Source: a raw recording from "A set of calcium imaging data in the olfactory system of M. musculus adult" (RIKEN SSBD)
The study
In vivo two-photon GCaMP imaging of the adult mouse olfactory system (sensory neuron cell bodies, their axon terminals in glomeruli, and mitral/tufted cells), comparing activity during nasal airflow and during odors at several dilutions.

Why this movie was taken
It is one of many recordings in that collection, not chosen for what it shows, and may be uneventful. It shows mitral/tufted cells of the olfactory bulb (dendrites in glomeruli, inferred) in a living mouse. Odor (valeraldehyde 1:10000) and periodic airflow (one artificial sniff per 0.6 s) are inferred from file labels, the airflow also from the series' signals; a companion recording used continuous airflow. Stimulus times were not recorded; onset of the first of six presentations is put at about 48 s, inferred from sampled trials of the series. Both panels show the same 509 x 24 µm strip. Top: GCaMP fluorescence (gray, brighter when calcium rises), lightly smoothed. Bottom: dF/F against the mean of 41-46 s, blurred by 4 µm: black no change, red +30%, yellow +80%, white +150% or more, blue -25%, cyan -50%. There are 188 frames, 0.106 s apart, each the mean of 3 scans, covering 41.0-60.8 s of a 315 s recording. Motion, bleaching and detector offset are uncorrected.

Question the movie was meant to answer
Does fluorescence in the strip change around the inferred odor time or with the airflow cycle, and if so where, when and in which direction?

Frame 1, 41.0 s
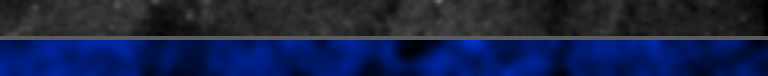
Mitral and tufted cells, the output neurons of the olfactory bulb, each send one apical dendrite into a glomerulus, where its tuft meets axons of sensory neurons that express the same odorant receptor. Glutamate from those axons depolarizes the tufts, calcium enters, and GCaMP brightens. Periglomerular and short-axon cells inhibit the tufts and axon terminals, so an odor can raise calcium in one glomerulus and lower it in another. Sensory neurons in other mouse work also respond to airflow itself, probably by mechanosensation, so each artificial sniff can drive the bulb without odor. The experiment asks how dilute valeraldehyde, expected near 48 s, adds to or alters that 0.6 s rhythm.

The dendrites now appear to be in a low-calcium moment before the odor: nearly the whole strip sits modestly below its own 41-46 s mean. Labelled neuropil is dim and finely mottled, divided by darker gaps that are probably vessels or spaces between glomeruli, and these gaps show little drop. So broad a dip would fit the trough between sniffs, when tufts across several glomeruli share the same drive, but a small shift in focus could dim everything similarly. One frame cannot separate these; a repeat every 0.6 s would favour airflow.

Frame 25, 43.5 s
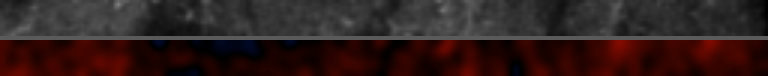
The tufts are probably being driven up and down together by the airflow, with no odor yet expected. Calcium across most of the strip peaks near 41.3, 41.9, 42.4 and 43.0 s and bottoms near 41.5, 42.2, 42.8 and 43.3 s, so four whole cycles pass at about one per 0.6 s, the rate of the artificial sniffs. By 43.5 s the next rise has begun. Each cycle climbs in about 0.2 s and falls over somewhat longer, as expected if a sniff opens a short burst of calcium entry that is then cleared.

The end tufts, outside the wide dark gap, swing most, from about -20% to +15% of their mean, and the territory beyond the narrow gap nearly as much, while the wide gap moves only about a third as far. A small central patch stays slightly raised during the 42.7 s trough. Differing sensory input to each glomerulus could explain this. The tissue shows no sideways shift in step with the cycle; focus movement in depth cannot be excluded. The present rise is therefore best taken as baseline rhythm.

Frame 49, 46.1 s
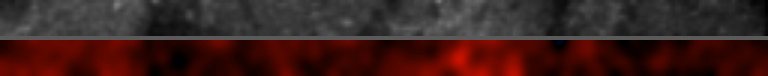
The tufts keep following the airflow, and one glomerular territory gives an extra-strong response of its own before any odor is expected. Calcium falls nearly everywhere to a trough at 44.0 s, then rises first in the territory on the central side of the wide dark gap: it is about +15% by 44.1 s, while the end tufts are only at their mean and the territory beyond the narrow gap is still below. It reaches nearly +20% at 44.2 s, about twice its usual peak, and stops at the borders of that territory. Local borders fit a brief increase in sensory or intrinsic drive to one glomerulus better than a movement of the whole tissue. By 44.4 s it is back at its mean.

The shared rhythm then continues, with peaks near 44.8, 45.5 and 46.1 s and troughs near 44.6, 45.1 and 45.8 s, still one cycle per 0.6 s. The strongest peak moves between territories, from beyond the narrow gap at 44.8 s to the central tissue at 46.1 s, at about +15 to 20%. Glomeruli therefore vary from sniff to sniff without odor, so a modest local rise is not evidence of an odor response.

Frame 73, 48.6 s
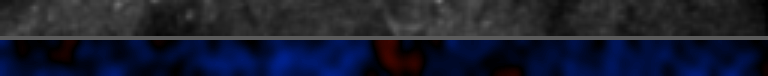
The airflow rhythm continues up to the inferred odor time, but the tufts no longer share it equally. Calcium peaks near 46.6, 47.2, 47.8 and 48.4 s with troughs near 46.4, 46.9, 47.6 and 48.2 s, one cycle per 0.6 s. The 47.8 s peak is strong in the end tufts outside the wide dark gap, at about +19%, and in the neuropil just beyond the narrow gap, at about +14%, while everything between the two gaps barely leaves its mean. Those tufts may have received less sensory drive or more local inhibition on that sniff.

A small curved central process then brightens on its own at 48.3 s, reaching about +25 to 30% while its neighbors are still near their mean, and stays raised through 48.5 s. Other fine structures in the strip do not sharpen to match throughout these frames, so a dendrite with its own calcium rise is more likely than a focus shift, which still cannot be excluded. By 48.6 s most tissue is in the ordinary falling phase of the cycle. An odor response cannot yet be claimed.

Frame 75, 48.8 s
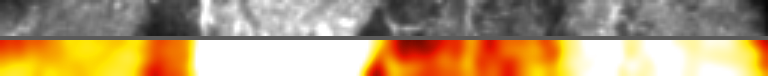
The mitral and tufted cells now respond strongly, in a pattern that fits the arrival of valeraldehyde. From the 48.6 s decline, calcium climbs first in two territories, the neuropil on the central side of the wide dark gap and that beyond the narrow gap, both at about +35% by 48.7 s, when the airflow cycle should be at its trough. Both largely reach or exceed +150% by 48.8 s, a point of the cycle that was low at 45.2 and 48.2 s, so this is not just a taller airflow peak. The sharp, stationary borders and the size of the rise also argue against focus movement.

The tufts in these two territories probably receive the strongest sensory input. The central tissue and the end tufts outside the wide gap are both still near their mean at 48.7 s and reach about +20 to 60% and +55 to 80% a frame later. Weaker input would cross the visible threshold later even if it began together, so this one-frame difference need not be a true delay. The dark gap's smaller rise may be scattered light from its neighbors. No territory shows suppression at 48.8 s.

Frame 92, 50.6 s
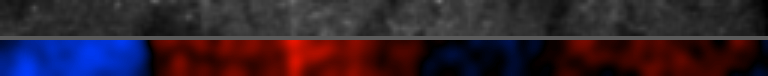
The tufts answer the odor in sniff-paced bursts lasting about a second, and the end tufts then swing from excitation to suppression. Calcium peaks across the strip at 49.0 s, sags at 49.3 s and peaks again at 49.5 to 49.6 s, one airflow period later. The end tufts go from about +90% to +15% and back to +84%, and the territory beyond the narrow gap dips from +150% or more to about +80%; its partner beside the wide gap stays above the display ceiling. The central tissue peaks with the others at 49.0 to 49.1 s, at nearly +100%, and reaches only about +60% on the second burst, so its tufts may adapt or meet more inhibition.

By 50.0 s calcium has fallen steeply. The territory beyond the narrow gap alone makes a clear third rise, to about +70 to 85% at 50.1 s, as if its tufts were still sensitive to the last of the odor, while its partner just decays. The end tufts are already at -15% at 50.0 s, stay near -10% when an airflow peak is due at 50.1 to 50.2 s, and sink to about -30% by 50.5 s. That missed peak is more than an airflow trough. Inhibition could produce it, but in other mouse work calcium suppression in these cells usually accompanied reduced glutamate input [PMC8059884].

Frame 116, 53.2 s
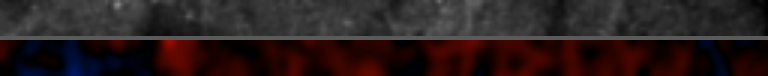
The tufts settle back into the airflow rhythm, but the end tufts now ride on a lowered baseline. Calcium peaks near 50.9, 51.4, 52.0, 52.6 and 53.2 s with troughs near 51.2, 51.8, 52.3 and 53.0 s, the same 0.6 s cycle as before odor. In the end tufts the peaks reach only about -8 to +4%, where they were +8 to +19% before odor, and the troughs sink to about -30%. Averaged over whole cycles they sit near -13%, while the territory beyond the narrow gap is back at its old mean. A loss confined by the wide gap is not uniform bleaching or an airflow trough, so these tufts are probably suppressed, by inhibition or by reduced sensory input.

The neuropil on the other side of the gap keeps a small excess, averaging about +5%, strongest in a narrow upright process within it that stays several percent above its surroundings, possibly a dendrite clearing calcium slowly; between peaks most of that neuropil already dips below its mean. Central tissue averages about -8% and recovers to slightly above its mean only at the 52.0 and 53.2 s peaks, so it may share a milder suppression.

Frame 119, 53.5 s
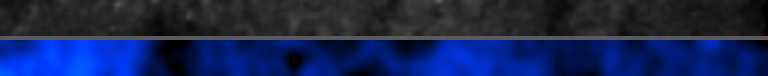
The tufts drop from an airflow peak into a trough, probably because sensory drive wanes between artificial sniffs. Calcium is near or above its mean through most of the strip at 53.2 s and below it almost everywhere by 53.5 s, half of a 0.6 s cycle.

The territories fall in a slightly different sequence on this sniff. Central tissue weakens first, at 53.3 s, while both odor-responsive territories stay raised and strengthen a little; these are near their mean at 53.4 s and low only at 53.5 s. Different input strength or local inhibition could explain this, and it argues against a uniform focus shift, although the steps are single frames. The end tufts fall deepest, to about -30%, and have only just reached their mean at the preceding peak. Both ends of their swing are about 10% lower than before odor, so their suppression appears to persist under the rhythm.

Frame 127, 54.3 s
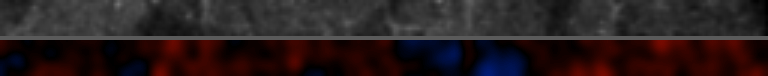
The tufts go through a full airflow cycle and begin another, about six seconds after the inferred odor. Calcium stays low through 53.6 s, climbs by 53.8 s, falls by 54.0 s and rises again by 54.3 s. With the 53.2 s peak, the peaks remain about 0.6 s apart.

The two odor-responsive territories exceed their mean on both peaks, at about +5 to 10%, but central tissue stays slightly below at 53.8 s and in patches at 54.3 s. Weaker sensory drive or lateral inhibition from active neighbors could explain this, though that tissue also barely rose at 47.8 s, before odor. The end tufts swing between about -30% and their mean; the intervening trough at 54.1 s is as deep as the one before, and the 53.8 s peak still falls short of the mean. Their suppression is therefore still present. They lose about a quarter of their fluorescence within 0.2 s, no faster than they lost the odor signal, so the indicator can follow such a fall and movement need not be invoked.

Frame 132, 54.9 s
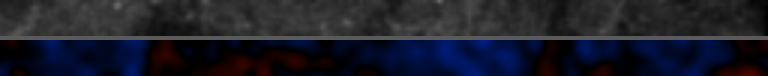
The tufts complete another airflow cycle, with calcium falling gradually and then returning abruptly, as expected if each artificial sniff drives quick calcium entry followed by slower clearance. The two odor-responsive territories peak at 54.4 to 54.5 s, most strongly in an upright process at the edge of the wide dark gap that also shone during the odor response and may be a dendrite. The whole strip then declines to a trough at 54.8 s, about 0.6 s after the previous one. By 54.9 s most neuropil has rebounded sharply, with parts of the neuropil beside the gap already above their mean.

The end tufts only reach their mean at this peak and decline slightly ahead of both responsive territories, to about -30%. Weaker or briefer sensory input could explain this, as could local inhibition. Their trough is as deep as at 53.5 s and deeper than any before odor, and their peak is lower, so they still appear suppressed under the rhythm.

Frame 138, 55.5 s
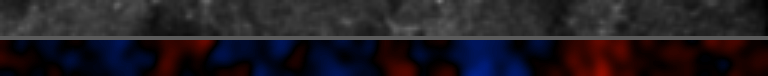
The tufts go through one more airflow cycle, with no new odor-like response. Calcium rises across most of the strip by 55.0 s and stays up in both odor-responsive territories at 55.1 s. It drops through 55.2 s to a strip-wide trough at 55.3 s, stays low at 55.4 s and rebounds sharply by 55.5 s, about 0.6 s after the last rebound. Each sniff probably renews sensory input that then lapses.

The end tufts fall from about their mean to nearly -30% within 0.2 s, much as on the cycles since the odor. The fall is no steeper than their loss of the odor signal, so lapsing drive and calcium clearance can account for it. At 55.5 s the neuropil just beyond the narrow gap leads the rebound, at about +10%, while much central tissue stays below its mean.

A small excess persists inside the wide dark gap, where low baseline light can exaggerate dF/F; it may be out-of-focus light from responsive tufts nearby and is not itself evidence of a labelled dendrite there.

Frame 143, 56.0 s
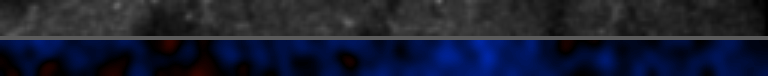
The tufts complete another airflow cycle without a new odor-like response. Calcium peaks across most of the strip at 55.6 s and lapses first in the end tufts, which slip just below their mean by 55.7 s while both odor-responsive territories stay raised. It then falls everywhere except the wide dark gap, reaching a trough at 55.9 s, about 0.6 s after the last. On this sniff the sensory drive to the end tufts may have been weaker, or local inhibition cut it short.

Those tufts sink to about -30%, then regain most of that within one frame, by 56.0 s, as a new sniff could drive. Both the fall and the rise stay within the speed the indicator showed during the odor response. The gap's steadiness fits its lack of labelled tufts, though uncorrected detector offset would also mute its changes.

Central tissue nearest the narrow gap stays below its mean even at the 55.6 s peak and recovers least by 56.0 s. Lingering inhibition is possible, but so are bleaching and focus drift.

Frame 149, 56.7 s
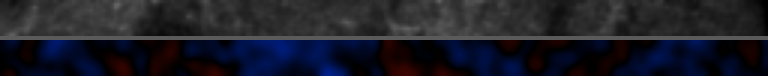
The tufts complete another airflow cycle, still without a second odor-like response. Calcium peaks across most of the strip at 56.1 to 56.2 s, returns to near or below its mean by 56.4 s, and falls to a trough at 56.5 to 56.6 s before rebounding at 56.7 s, probably as the next sniff renews sensory input.

The end tufts rise to about +11% at 56.1 s, their first peak in the pre-odor range since the odor, and weaken by 56.2 s while the responsive neuropil across the wide gap strengthens slightly. Their troughs still approach -30%, but averaged over the cycle they are only about 7% below their old mean, roughly half the earlier deficit, so their suppression is probably fading.

Most central tissue stays slightly below its mean even at the peak. A curved process there is faintly above its mean at 56.7 s, when the neuropil beside the wide gap is still low. The difference is a few percent, too small to call it an early-activated dendrite.

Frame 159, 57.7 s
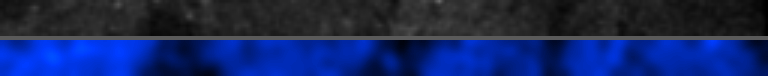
The tufts go through another airflow cycle and fall into a second trough, still without a second odor-like response. Calcium is modestly raised beyond the narrow gap at 56.9 s, falls across the strip by 57.1 to 57.2 s, recovers at 57.4 s and is low nearly everywhere by 57.7 s, close to the expected 0.6 s spacing.

The territories change order. At 57.4 s the end tufts and the central tissue near the narrow gap rise to about +5%, while the territory beyond that gap only reaches its mean, and the end tufts stay slightly raised at 57.5 s when most other tissue slips below its mean. Their input therefore does not end first on every sniff; local inhibition or sensory input may vary between sniffs. The end tufts then drop to nearly -30% within 0.2 s, a fall the indicator could follow after the odor.

Central tissue near the narrow gap exceeds its mean at 57.4 s, arguing against steady inhibition or bleaching there. The curved process does not lead this rise.

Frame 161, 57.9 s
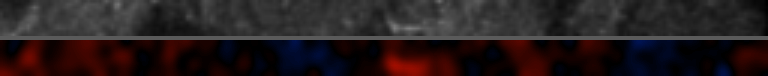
The tufts rebound from the trough, probably as the next artificial sniff renews sensory input. The end tufts climb from nearly -30% at 57.7 s to slightly above their mean by 57.9 s, and most other neuropil returns close to its mean over the same 0.2 s. The rise is modest and patchy, so this is rhythm and not a second odor response.

A curved central process leads it. It is already raised, up to about +20%, at 57.8 s, while almost everything around it remains below its mean, and it stays bright at 57.9 s. The same process brightened alone for about 0.3 s at 48.3 s. It may be a dendrite whose calcium sometimes rises on its own, apart from the surrounding tufts. A fine oblique process among the end tufts also becomes clearer, as a focus shift could cause, but most other fine structures and bright spots across the strip keep their usual contrast, so a local calcium rise fits better. Movement in depth still cannot be excluded.

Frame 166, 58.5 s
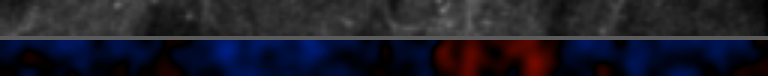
The tufts complete another airflow cycle, and one compact group now leads the next rise. Calcium is only modestly raised across most of the strip at 57.9 to 58.0 s, with the curved central process still brightest until 58.1 s; it slips by 58.2 s and falls to a trough at 58.3 to 58.4 s, close to the expected spacing. The end tufts again sink deepest, to about -25%, while the wide gap changes least.

By 58.5 s central tissue between the curved process and the narrow gap jumps from about -15% to roughly +5 to 10%, while its neighbors only approach their mean. This patch spans about 80 µm, a plausible glomerulus, so its tufts may have received earlier or stronger input on this sniff. Its distinct borders argue against purely strip-wide movement, although an upright process sharpening within it leaves focus change possible. One such frame is not a second odor response.

The curved process, raised at the previous peak, does not lead this rebound, so its early rise is not a regular feature of the cycle.

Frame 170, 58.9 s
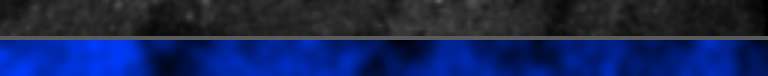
The tufts finish another airflow cycle, with the compact central group leading it and no second odor-like response. That group stays raised, at about +10 to 12%, through 58.6 and 58.7 s, while most other tufts reach or only slightly exceed their mean at 58.6 s. Its sharp borders over three frames make a brief, local gain in sensory input more likely than flicker, so it may be one glomerulus. An upright process within it brightens at the same time, but fine structures elsewhere in the strip keep their contrast, so a general focus shift does not readily explain the event.

The territory beyond the narrow gap joins later, at 58.7 s, then lingers near its mean with the central group at 58.8 s, when the end tufts and the responsive neuropil across the wide gap have already fallen. Input may reach these glomeruli with different strength or duration on a given sniff. By 58.9 s nearly all are low, about 0.6 s after the last trough, with the end tufts again deepest at about -25%.

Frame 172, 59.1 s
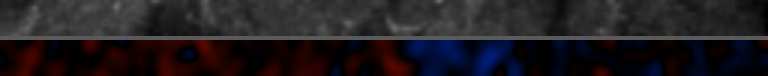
The tufts come out of the trough with another abrupt rebound, probably driven by the next artificial sniff. Calcium lifts only slightly by 59.0 s, when the end tufts are still near -20%, then jumps by 59.1 s to their mean or slightly above it across the end tufts and the responsive neuropil beside the wide gap. The territory beyond the narrow gap returns only to about its mean, so nothing here resembles a second odor response.

The compact central group, which led the last rebound, now lags at about -5 to -10%. Its sensory input or local inhibition may vary between sniffs, but its lead was not a fixed phase. The curved process at its border sharpens as the group stays dim, together with the oblique process among the end tufts, the same pairing seen at 57.8 to 57.9 s. Here an upright process inside the dim group also sharpens and some bright spots fade, so a small focus shift is a fair explanation for this frame.

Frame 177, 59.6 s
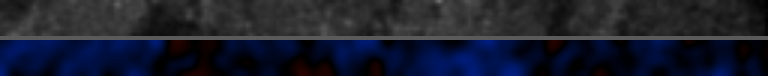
The tufts complete another airflow cycle without a second odor-like response, as sensory drive probably rises and lapses with the sniff. Calcium peaks modestly at 59.2 s, at about +5% in the end tufts and beyond the narrow gap, then falls to a strip-wide trough at 59.5 s, about 0.6 s after the last. By 59.6 s most of the loss is regained, though much neuropil stays below its mean.

The responsive neuropil beside the wide gap falls first, at 59.3 s, while the end tufts and the territory beyond the narrow gap remain raised. The end tufts therefore have no fixed early offset, and the duration of the response probably varies between sniffs.

The compact central group never exceeds its mean on this cycle, after leading the one that peaked at 58.6 to 58.7 s. Weak input or local inhibition could explain that. The curved process at its border stays sharp at 59.2 s while the group is dim, so a focus shift remains plausible.

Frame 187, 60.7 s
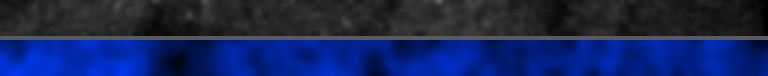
The tufts complete another airflow cycle and nearly a second, with no new odor-like response. Calcium is modestly raised at 59.8 s and mostly below its mean by 60.0 s. It reaches a strip-wide trough at 60.1 to 60.2 s, rebounds at 60.4 s and is low again by 60.7 s. The spacing still fits one sniff per 0.6 s, so sensory drive probably keeps rising and lapsing.

The 60.4 s rebound is broad, at about +8% in the end tufts and beyond the narrow gap. By 60.5 s the compact central group is back at its mean while the neuropil beside the wide gap stays slightly raised, so the territories still fall out of step.

The curved process dims by only about 8% at 60.2 s, when its neighbors drop by about 18%, and is the first to pass its mean, at 60.3 s. A dendrite with separate calcium could do this, but so could a focus shift. The end tufts fall to about -22% at 60.7 s, a trough within their pre-odor range, and their peaks now exceed their old mean slightly, so their suppression after odor has largely lifted.

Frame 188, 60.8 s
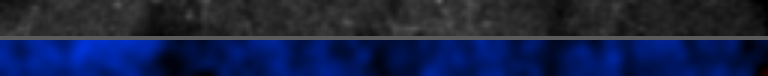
The tufts are still in the airflow trough but are starting to leave it, slightly unevenly, probably as drive from the next sniff begins. Calcium in the responsive neuropil beside the wide gap and in the tissue beyond the narrow gap regains about a third of its deficit since 60.7 s, reaching roughly -10%. The central tissue lies at about -12% and the end tufts recover least, to about -18%, much as they lagged at 59.0 s before their abrupt rebound. Weaker sensory input or local inhibition could hold them back, but a single frame cannot establish a lag.

This timing keeps the rhythm near 0.6 s, about 12 s after odor onset. The one clear odor response remains the surge of about a second from 48.7 s, strongest in two territories. Beneath the rhythm, the end tufts then sat about 10 to 15% below their pre-odor average for several seconds and have since nearly recovered, so a suppression or loss of drive followed the odor there.

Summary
Mitral and tufted cells extend dendritic tufts into glomeruli, where sensory axons excite them and local interneurons can inhibit them. Before odor, from 41.0 s, tuft calcium rose and fell across most of the strip with a 0.60 s period, probably because each artificial sniff drives sensory input; one territory gave a brief extra response at 44.1 to 44.2 s. At 48.7 s calcium surged in two territories, on the central side of the wide dark gap and beyond the narrow one, and largely exceeded +150% by 48.8 s. Central and end tufts rose less, to about +90 to 100%, peaking together near 49.0 s. A second burst followed at 49.5 to 49.6 s, and the territory beyond the narrow gap alone made a clear third at 50.1 s. The end tufts fell below baseline at 50.0 s and to about -30% at 50.5 s. The rhythm then continued to 60.8 s without a second odor response, while the end tufts' average stayed 10 to 15% low until about 55.5 s and then recovered.

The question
Yes, in both respects. Fluorescence rises sharply near the inferred odor time, from 48.7 s for about a second, most in two territories, at a point of the airflow cycle that was low before. Valeraldehyde is the likely cause, but stimulus times were not recorded and only one presentation is seen. Fluorescence also follows the airflow: the 0.60 s rhythm carries about 70 to 90% of the fluctuation in the labelled territories before odor, and is essentially absent from the same field in the companion recording under continuous airflow. The tissue does not shift sideways with the cycle, and the baseline falls are no steeper than those after the odor bursts, so calcium is the simplest source; movement in depth was not measured. A decrease follows the odor in the end tufts, in both the peaks and troughs of their rhythm, and a similar, smaller dip follows it in the companion.

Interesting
1. The end tufts rose with the odor, missed the next airflow peak and stayed low on average for about five seconds, with a sharp border against raised neighbors. The decrease is fairly secure. Its cause could be lateral inhibition or reduced input; in other work, suppressed mitral and tufted calcium was nearly always accompanied by reduced glutamate input [PMC8059884]. Imaging glutamate and calcium together in this glomerulus, then blocking GABA receptors, would separate these.

2. The odor response came in bursts one sniff apart, and only the territory beyond the narrow gap gave a clear third. Its tufts may be more sensitive to residual odor. Confidence is moderate, from one presentation. Two bursts also appear in the companion under continuous airflow, so odor delivery may itself be pulsed. Averaging six presentations and imaging sensory terminals across concentrations would test this.

3. Small groups sometimes act alone without odor: a curved central process at 48.3 and 57.8 s, and a compact group about 80 µm wide at 58.5 to 58.7 s. They may be a dendrite and a glomerulus whose drive varies between sniffs. Confidence is low to moderate, because focus shifts are not excluded. A calcium-insensitive red marker and volumetric imaging would distinguish these.

